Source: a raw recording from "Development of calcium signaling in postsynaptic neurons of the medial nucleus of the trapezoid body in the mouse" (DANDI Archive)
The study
The medial nucleus of the trapezoid body (MNTB) is an auditory brainstem relay of glycinergic neurons, each driven by a giant glutamatergic synapse, the calyx of Held. Calcium was imaged in brainstem slices from mice aged one day to three weeks, spanning hearing onset at about day 12, during transmitter receptor agonists or trains of electrical stimuli.

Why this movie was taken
It is one of many recordings made to compare ages and stimuli; nobody chose it for what it shows, and it may be uneventful. Slice from a male mouse at postnatal day 14, electrical stimulation at 50 Hz; the same animal was also recorded at 10 and 100 Hz. Stimulus times are not stored. Widefield GCaMP fluorescence, brighter when calcium rises. Left: fluorescence at fixed contrast, not corrected for bleaching. Right: dF/F against each pixel's running 40 s median after removal of a linear trend (black -1.6%, dark grey no change, white +4.9%); slow or sustained changes are suppressed. Paired light and dark edges there suggest tissue movement; horizontal bands or uniform shifts may be optical. No motion correction. Every second raw frame is shown, about 2 s apart, 0 to 177.8 s; pixels binned 4x4. Scale not recorded; the picture may be rotated or mirrored.

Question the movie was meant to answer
Does calcium in MNTB cells of this age change during 50 Hz electrical stimulation, and if so, when and in which cells?

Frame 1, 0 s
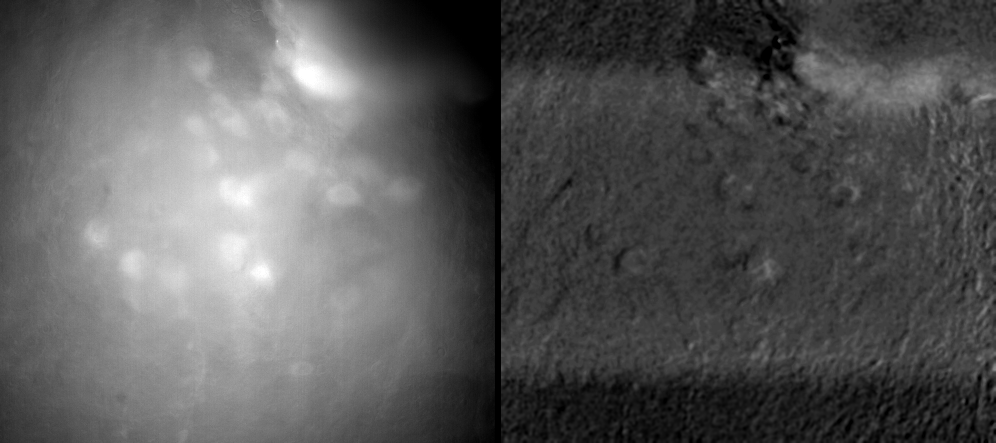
The MNTB neurons in this slice sit in a loose cluster, roughly fifteen to twenty rounded somata standing out from a hazy glow of GCaMP in out-of-focus cells and processes. From other work, each principal neuron receives one calyx of Held, whose many release sites let a single presynaptic spike fire the cell almost without fail; the neuron then inhibits its targets with glycine. Postsynaptic calcium can enter through voltage-gated channels during spikes and through NMDA and calcium-permeable AMPA receptors, while buffers, pumps and mitochondria clear it. Around hearing onset the NMDA receptors change: some studies report a loss, others maintained but faster currents, with a different subunit mix afterwards (both cited in PMC5541344). At day 14 a 50 Hz train, easily followed by this synapse, may therefore leave only a modest somatic calcium load. Only cells whose input axons are recruited should respond.

The neurons now appear to be at rest: no soma fills evenly with a dF/F rise. The light-and-dark crescents around several cells and the streaked texture at one side fit slight tissue movement, and the broad bands are probably optical. A few somata are much brighter than their neighbours, which could reflect GCaMP expression, depth in the slice or higher resting calcium, so brightness alone does not mark them as active.

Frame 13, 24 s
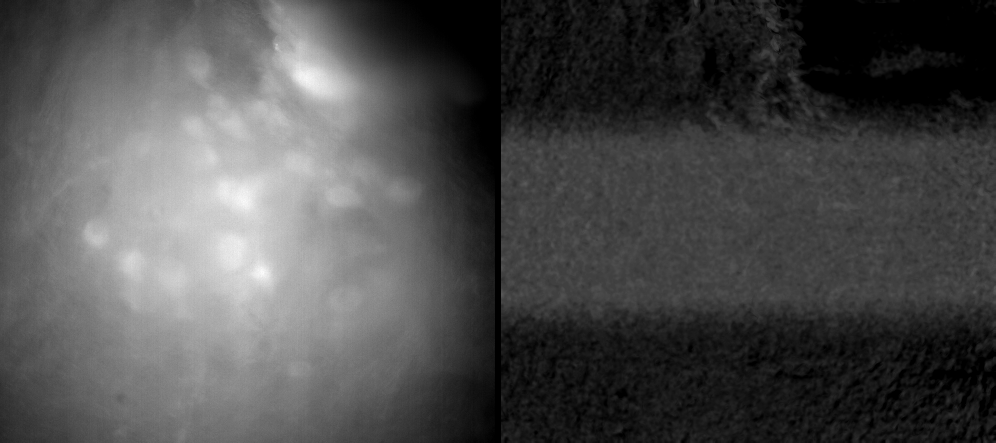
The MNTB neurons still show no calcium response: through 24 s, no soma brightens as a whole or stands out from the surrounding neuropil in dF/F. The cells therefore appear to be at rest, most simply because the train has not begun, though unrecruited axons or calcium loads too small to detect would look the same.

The slice itself jumps slightly between 4 and 6 s and then keeps creeping slowly in the same direction. Crescents edged several somata at 0 and 4 s and had almost gone by 8 s because the later creep is slow, while some cells changed sharpness slightly. The small bright patch on one of the brightest neurons faded at the same time and had a dark flank, so movement explains it better than a decaying calcium transient.

The broad bands were bright from 6 to 14 s, dark at 16 s, bright again at 18 s and dark from 20 s. Their straight edges cross tissue without following cells and the somata between them stay flat, so they are probably optical rather than a calcium wave.

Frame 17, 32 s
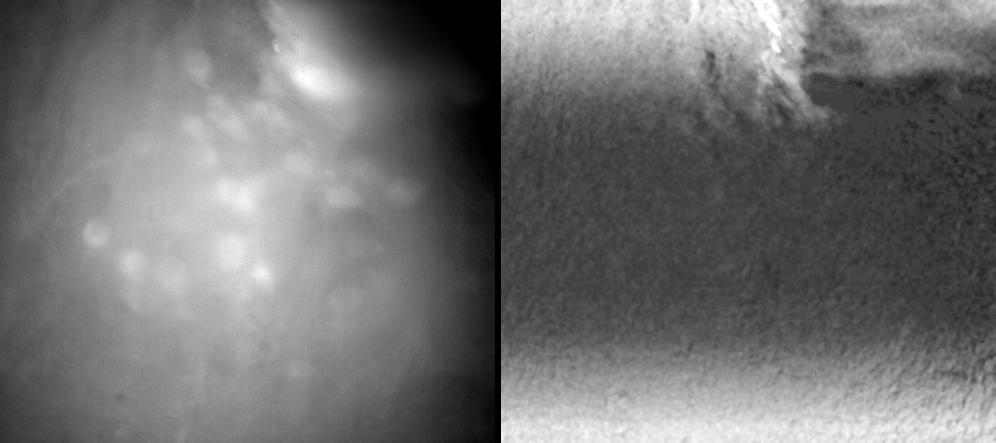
The MNTB neurons remain at rest through 32 s. No soma fills evenly with a dF/F rise, and the brightest cells in the middle of the cluster stay level with the neuropil between them. Recruited calyces should produce cell-shaped signals, so there is still no evidence that the train has begun or has loaded these neurons with detectable calcium.

The large rise between 28 and 32 s probably isn't synaptic. The areas on either side of the central cluster turn from dark to bright together, as they did at 8 to 12 s, with nearly straight boundaries. The brightening even includes the dim area beyond the brightest patch, where no cells are resolved. A neuropil calcium wave would be expected to spread through connected tissue and outline somata, so an optical change remains likelier.

The uppermost soma has a dark streak in both band phases, and bright streaks persist beside the bright patch. Slight tissue displacement explains these better than calcium changes.

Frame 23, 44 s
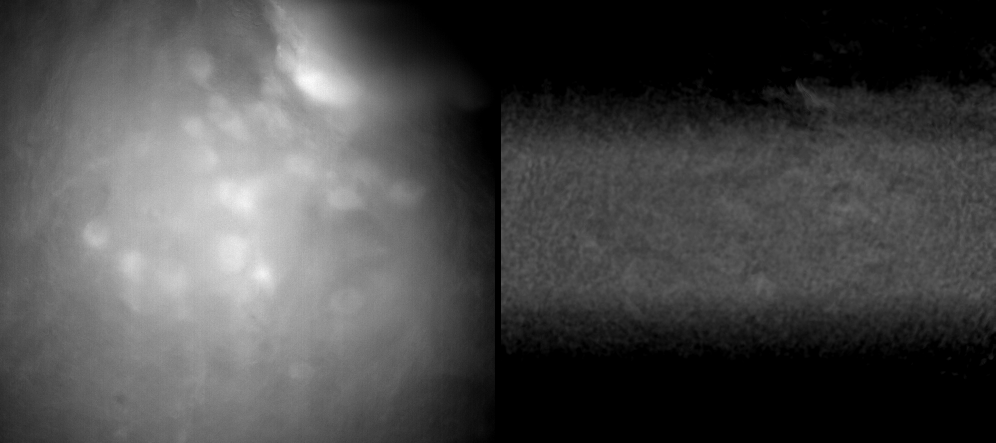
The MNTB neurons give at most a weak, doubtful hint of calcium entry in this interval. At 40 s, faint dF/F patches appear over several bright somata, including the small bright neuron low in the cluster, and over a diffuse area among the cells toward the bright patch. They fade through 42 and 44 s, which could fit a small load being cleared. However, the small neuron had a dark spot at 36 to 38 s and still has a dark flank at 40 s, while the streak beside the bright patch flips from light to dark. A slight shift in position or focus therefore explains the patches better than recruited calyces, though a small response in a few cells can't be excluded.

The outer bands go bright, neutral and bright again within 4 s, then drop sharply at 44 s, with the cell-free area included. That on-off pattern across unconnected regions strengthens the optical reading and isn't synaptic inhibition or calcium loss.

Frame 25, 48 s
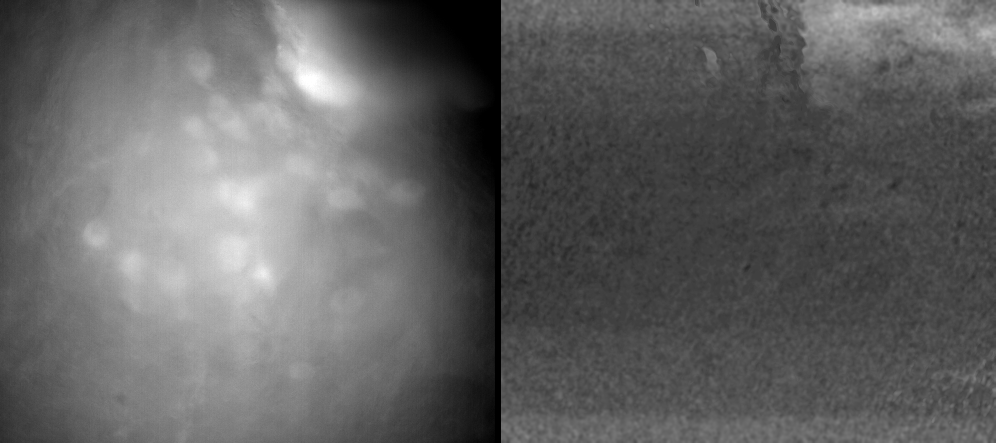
The MNTB neurons show no calcium response between 44 and 48 s. The faint patches left over a few somata at 44 s sink into the background by 48 s, and no soma then stands out in dF/F from the neuropil around it. The doubtful signal at 40 s is therefore not followed by a sustained or growing load. A calyx-driven train should instead raise calcium in individual cells while it lasts, so these neurons are probably still unstimulated or loading too little calcium to detect.

The outer areas stay dark through 46 s and become mildly bright by 48 s, while the central cluster dims slightly as one sheet. Opposite changes along straight borders, spanning many cells at once, are again probably optical. The rise is strongest from the bright patch into the dim, cell-free area beyond, which argues against a synaptic source.

The uppermost soma, which earlier carried a dark streak, now has a bright crescent on one flank only. That reversal fits tissue displacement better than calcium entry, which should fill the soma.

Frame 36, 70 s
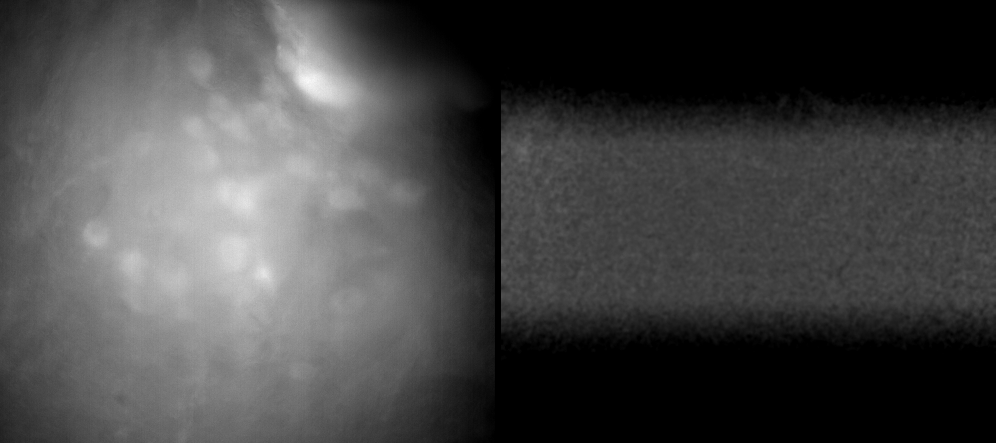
Calcium probably rises in tissue at the edge of the field, beyond the ring of resolved somata, in the clearest response so far. It is absent at 58 s in the part of the edge still readable then, present at 60 s and highest at 62 to 64 s, when the zone is about 2 to 3% above its baseline and a compact spot within it about 4%. Both fade through 66 s, with roughly a third of the spot's rise left at 70 s. The spot is only about half as wide as the isolated soma, so it may be a process, a small cell or part of a soma. The zone grades smoothly into the tissue, unlike the straight bands, as expected if fibres and neuropil nearest a stimulus were recruited.

Movement is an unlikely cause in the edge zone, where the tissue texture stays in place throughout. The bright patch's border does shift briefly at 62 to 66 s, so its bright edge is not safe evidence of calcium.

The rise shrinks to about 0.5% across the central cluster, and the MNTB somata there rise no more than the neuropil around them. That faint sheet could be weak neuropil calcium or light scattered from the edge. The sudden onset and gradual decline suggest the train began between 58 and 60 s, though no stimulus record confirms it. The straight-edged darkening at 68 and 70 s is probably optical and hides the outer somata.

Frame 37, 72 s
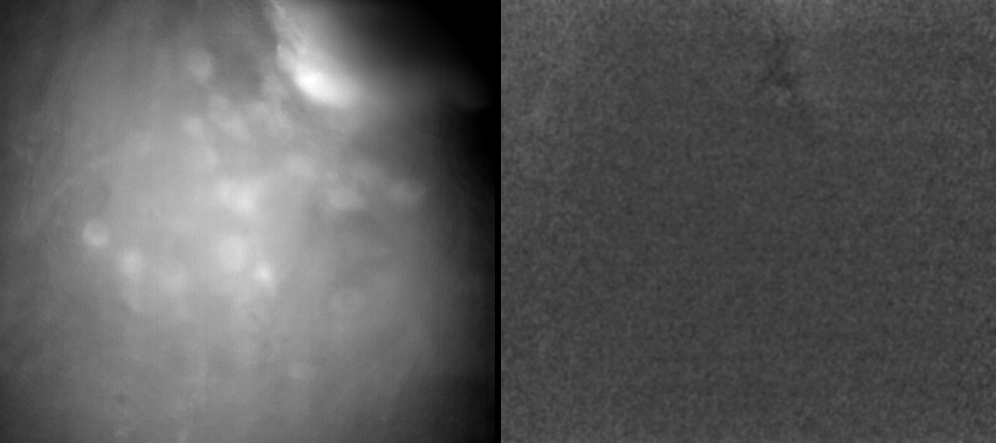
Calcium is probably still being cleared at the edge of the field at 72 s. A faint, diffuse brightness remains there, and the compact spot, though hard to see, is still about 1% above its earlier level, roughly a quarter of its peak. A tail lasting some ten seconds could come from slow pumping and buffering, from glia, or from a train that ran for several seconds; GCaMP's own decay would add to it.

The MNTB somata show no such tail. The outer ones, hidden at 70 s, can be read again, and neither they nor the central cluster stand out from the surrounding neuropil in dF/F. If the edge response marks the train, the calyces on these cells were either not recruited or left too little somatic calcium to detect.

The outer tissue returns to near baseline within one 2 s step, in cells and cell-free areas alike, which supports an optical cause for the dark bands rather than calcium being lost and regained. The small dark streak along the border of the bright patch lies on a steep brightness edge, where slight tissue displacement is the likeliest explanation.

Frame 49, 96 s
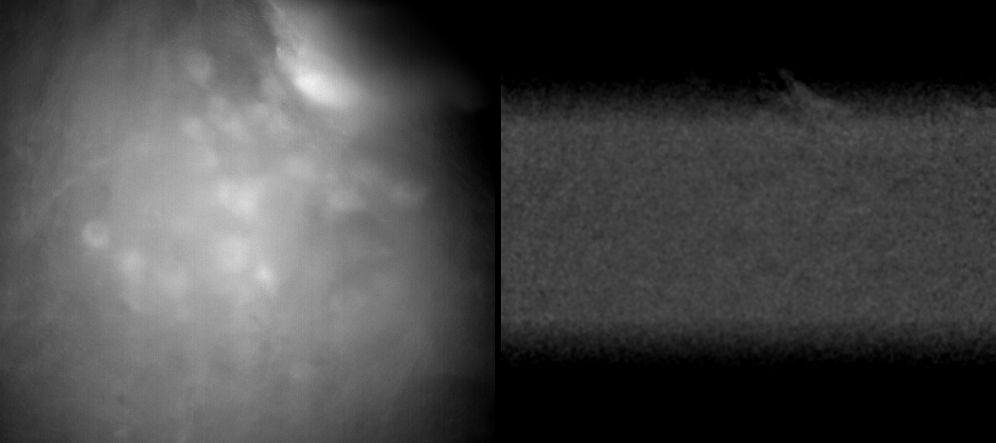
The edge tissue completes its recovery and the MNTB neurons stay quiet from 72 to 92 s, the steadiest stretch so far. The remaining signal in the compact edge spot fades to baseline by about 80 s and doesn't return, as expected if calcium is cleared after a single train. With the outer bands nearly absent, most resolved somata remain level with the surrounding neuropil in dF/F. Calyx-driven entry of even about half a percent above the neuropil should have been visible, though a slow, sustained rise could be suppressed by the running median.

The uppermost soma shows a faint crescent at 88 s that is gone by 92 s. Because it marks only one edge, and the bright patch's border turns from dark to bright over the same few seconds, slight tissue displacement explains it better than calcium entry.

At 96 s the outer tissue darkens abruptly along straight borders, through cells and the cell-free area alike. This probably optical drop hides the uppermost soma and other outer cells, while the central neurons remain readable and flat.

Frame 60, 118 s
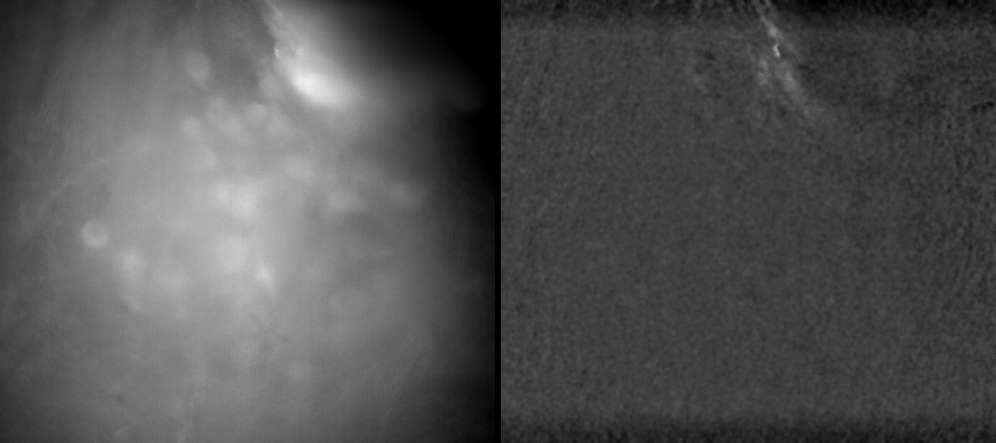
The MNTB neurons still show no calcium response between 96 and 118 s. The optical darkening of 96 s lifts at 98 s, returns more deeply at 100 s, when only the central somata can be read, and is gone by 102 s. The central somata are flat throughout, and the outer somata then show no whole-cell rise either. If a train ran here, it left no detectable somatic load in the sampled frames.

The main change lies along the border of the bright patch. A ragged bright streak is clear by 108 s, weakens at 114 s and strengthens again at 118 s. Calcium in recruited fibres could produce such a streak, but at 108 and 110 s it is paired with a dark line running into the cell-free area, while the tissue there slides steadily. The uppermost soma also gains a dark, incomplete rim at 118 s. Together these fit the tissue shifting or changing focus at a steep brightness edge, probably without synaptic activation.

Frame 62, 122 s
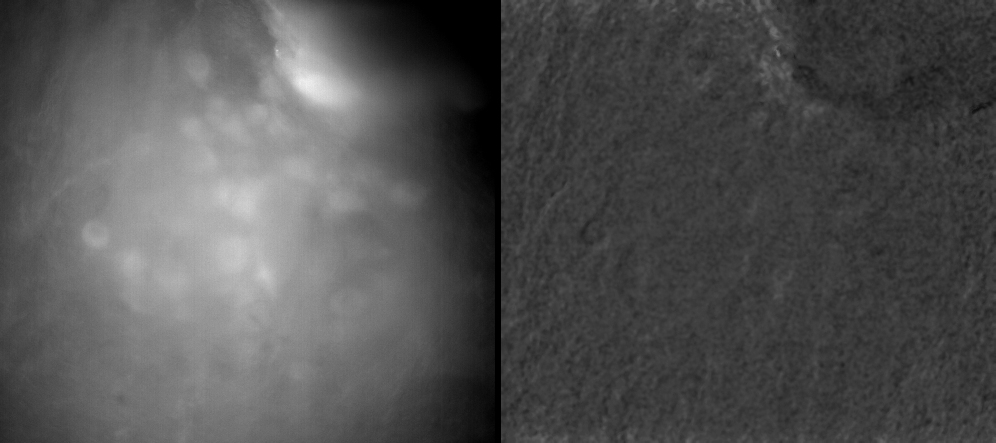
The MNTB neurons show no convincing calcium response between 118 and 122 s. At 120 s the central somata stay level with their neuropil, while the tissue on either side falls below the dF/F display limit along straight borders and recovers by 122 s. A drop and recovery this fast, shared by cells and the cell-free area, is again probably optical, and it leaves the outer somata unreadable at 120 s.

At 122 s the slice has probably shifted slightly. The isolated round neuron at the cluster's edge gains a thin dark crescent on one flank instead of filling, and fine streaks appear through the surrounding tissue. The faint brightening near the small bright neuron low in the cluster lies toward its flank, so displacement explains it better than calcium entry, though a tiny load can't be excluded. The border streak persists but weakens, beside a slightly darker cell-free area. Whether stimulation accompanied this shift can't be told.

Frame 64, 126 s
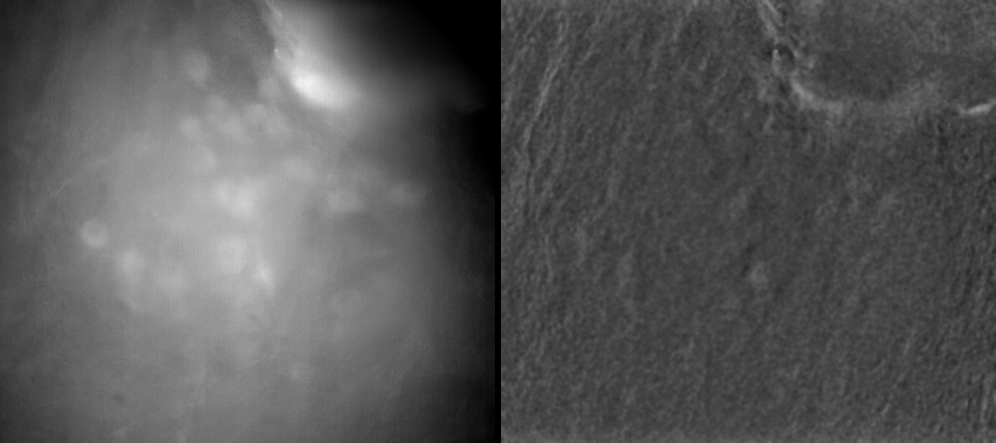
The slice moves further between 122 and 126 s, and the MNTB neurons show no calcium response clearly separable from that movement. The isolated round neuron shifts slightly outward from the cluster. Faint dF/F patches lie beside it, on its neighbour and on the small bright neuron low in the cluster, mostly toward the flank facing the shift. A shared offset fits displacement better than calyx-driven calcium entry, which should fill each soma. The patch by the small neuron is the most compact, so a small load there can't be excluded.

The strongest rise is a bright arc that forms by 126 s along the bright patch's border with the cell cluster. A separate streak farther along the edge of the cell-free area was dark at 122 s and is bright from 124 s. That reversal, with fine streaks strengthening across the tissue, points to movement or refocusing rather than recruited fibres. Stimulation itself could have jolted the slice, but nothing here shows it.

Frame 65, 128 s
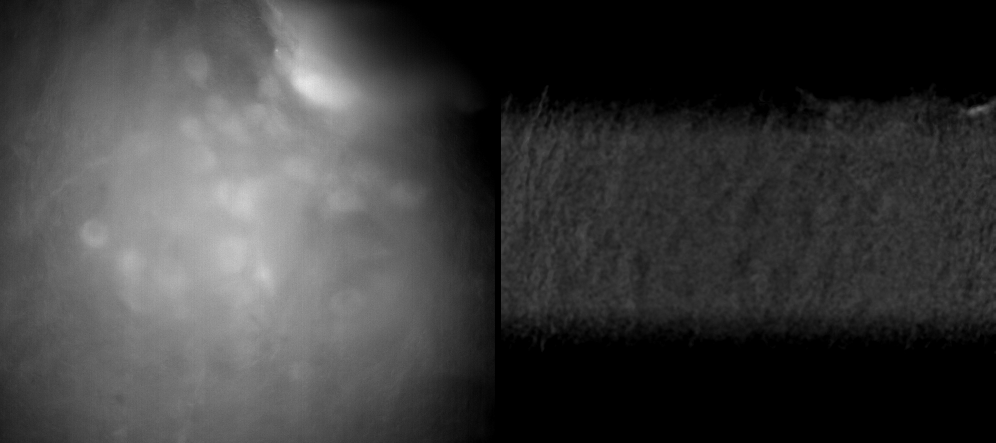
The MNTB neurons still readable at 128 s, those in the middle of the cluster, show no calcium response. None stands out as a filled soma, and the compact patch by the small bright neuron fades to a barely visible trace within 2 s. That could be a tiny load being cleared, but it is no larger than earlier flicker and followed a tissue shift, so it doesn't support sustained calyx-driven entry during a train.

The tissue on both sides drops below the dF/F display limit along straight borders, the cell-free area included, while the central strip dims slightly as a sheet. This is again probably optical. It hides the uppermost soma, the low outer cells and most of the bright arc, so whether the arc has ended can't be told.

The slice has probably not returned to its earlier position: fine streaks persist in the strip, and the streak at the edge of the cell-free area stays bright.

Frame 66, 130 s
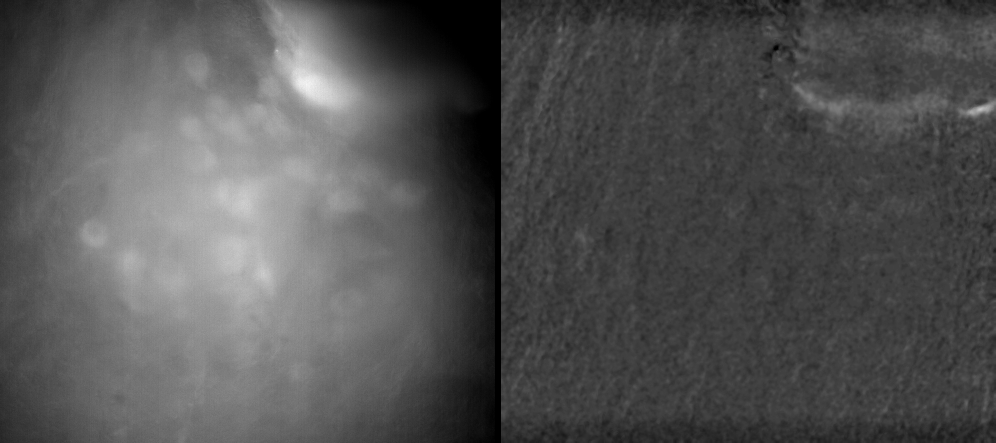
The MNTB neurons again show no calcium response at 130 s, now that almost the whole cluster can be read. The uppermost soma and the low outer cells, hidden at 128 s, are level with the neuropil around them, and the trace by the small bright neuron is no longer distinct. If calyces had been driven at 50 Hz in this gap, recruited somata should probably still hold some calcium, since GCaMP signals usually decay over about a second or more; a load below the noise remains possible.

The arc along the bright patch's border was hidden rather than ended: it reappears where it was at 126 s, and the streak by the cell-free area stays bright. Dark specks mark the patch's other edge, and the isolated round neuron has only a faint patch toward its outer flank. Persistent signals confined to such edges fit a slice that has settled in a slightly new position or focus better than calcium in recruited fibres.

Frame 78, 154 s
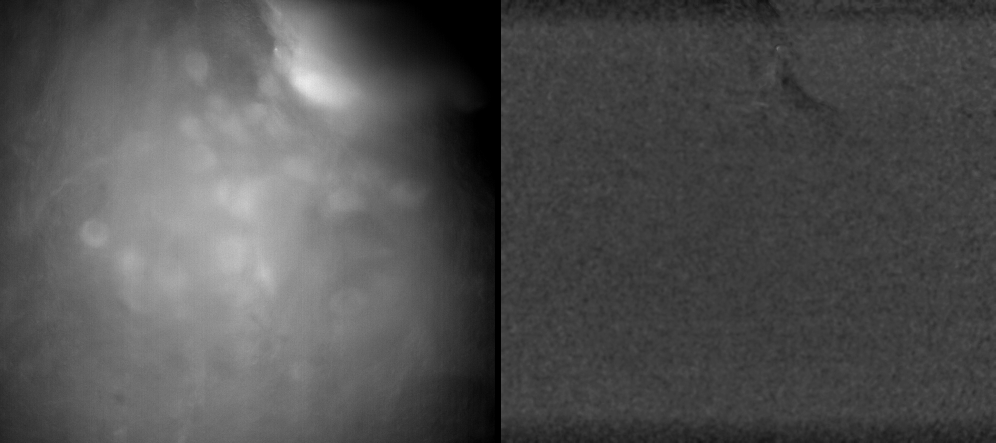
The MNTB neurons show no calcium response between 130 and 154 s. Central somata stay level with their neuropil throughout. The outer somata look equally flat once a straight-edged, probably optical darkening, which begins at 138 s and is deepest at 140 s, clears by 142 s. Around 146 s the tissue is almost featureless in dF/F, so cell-shaped signals of a few percent should have been easy to see. Either no train ran at these times, or recruited cells buffered and cleared their calcium below detection between frames.

The arc on the bright patch's border is strongest at 132 s, weakens from 134 s and has almost gone by 146 s, along with the fine streaks. By 150 s part of that border and the streak by the cell-free area have turned dark, and they weaken by 154 s. Calcium clearance could explain the fading, but the tissue at the patch slides back along one direction over the same period, mostly by 136 s, while keeping its offset along the other. Partial return of the slice therefore explains the fading and reversal better. The running median adapting to the earlier shift may also contribute.

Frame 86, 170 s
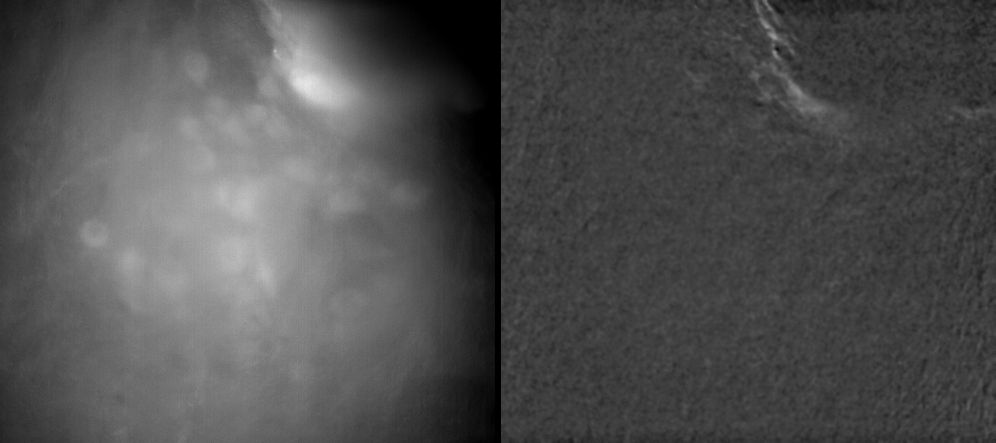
The MNTB neurons show no calcium response between 154 and 170 s. The outer bands are now weak, so nearly the whole cluster can be read, and the somata away from the bright patch stay level with their neuropil. A 50 Hz train that loaded recruited cells by a few percent should have been visible here.

The slice instead seems to drift again. The dark border of the bright patch fades by 160 s, then turns bright from 162 s and strengthens until about 168 s. Recruited fibres could gain calcium over several seconds, but the rise comes as paired light and dark lines, and a cell beside the patch gains only a bright rim. The uppermost soma likewise shows a faint partial edge. The streak by the cell-free area flips from dark at 160 s to bright by 168 s, and fine streaks spread through the tissue by 170 s. This repeats the pattern of 122 to 126 s, supporting recurring displacement or refocusing, whose cause isn't shown, over synaptic activation.

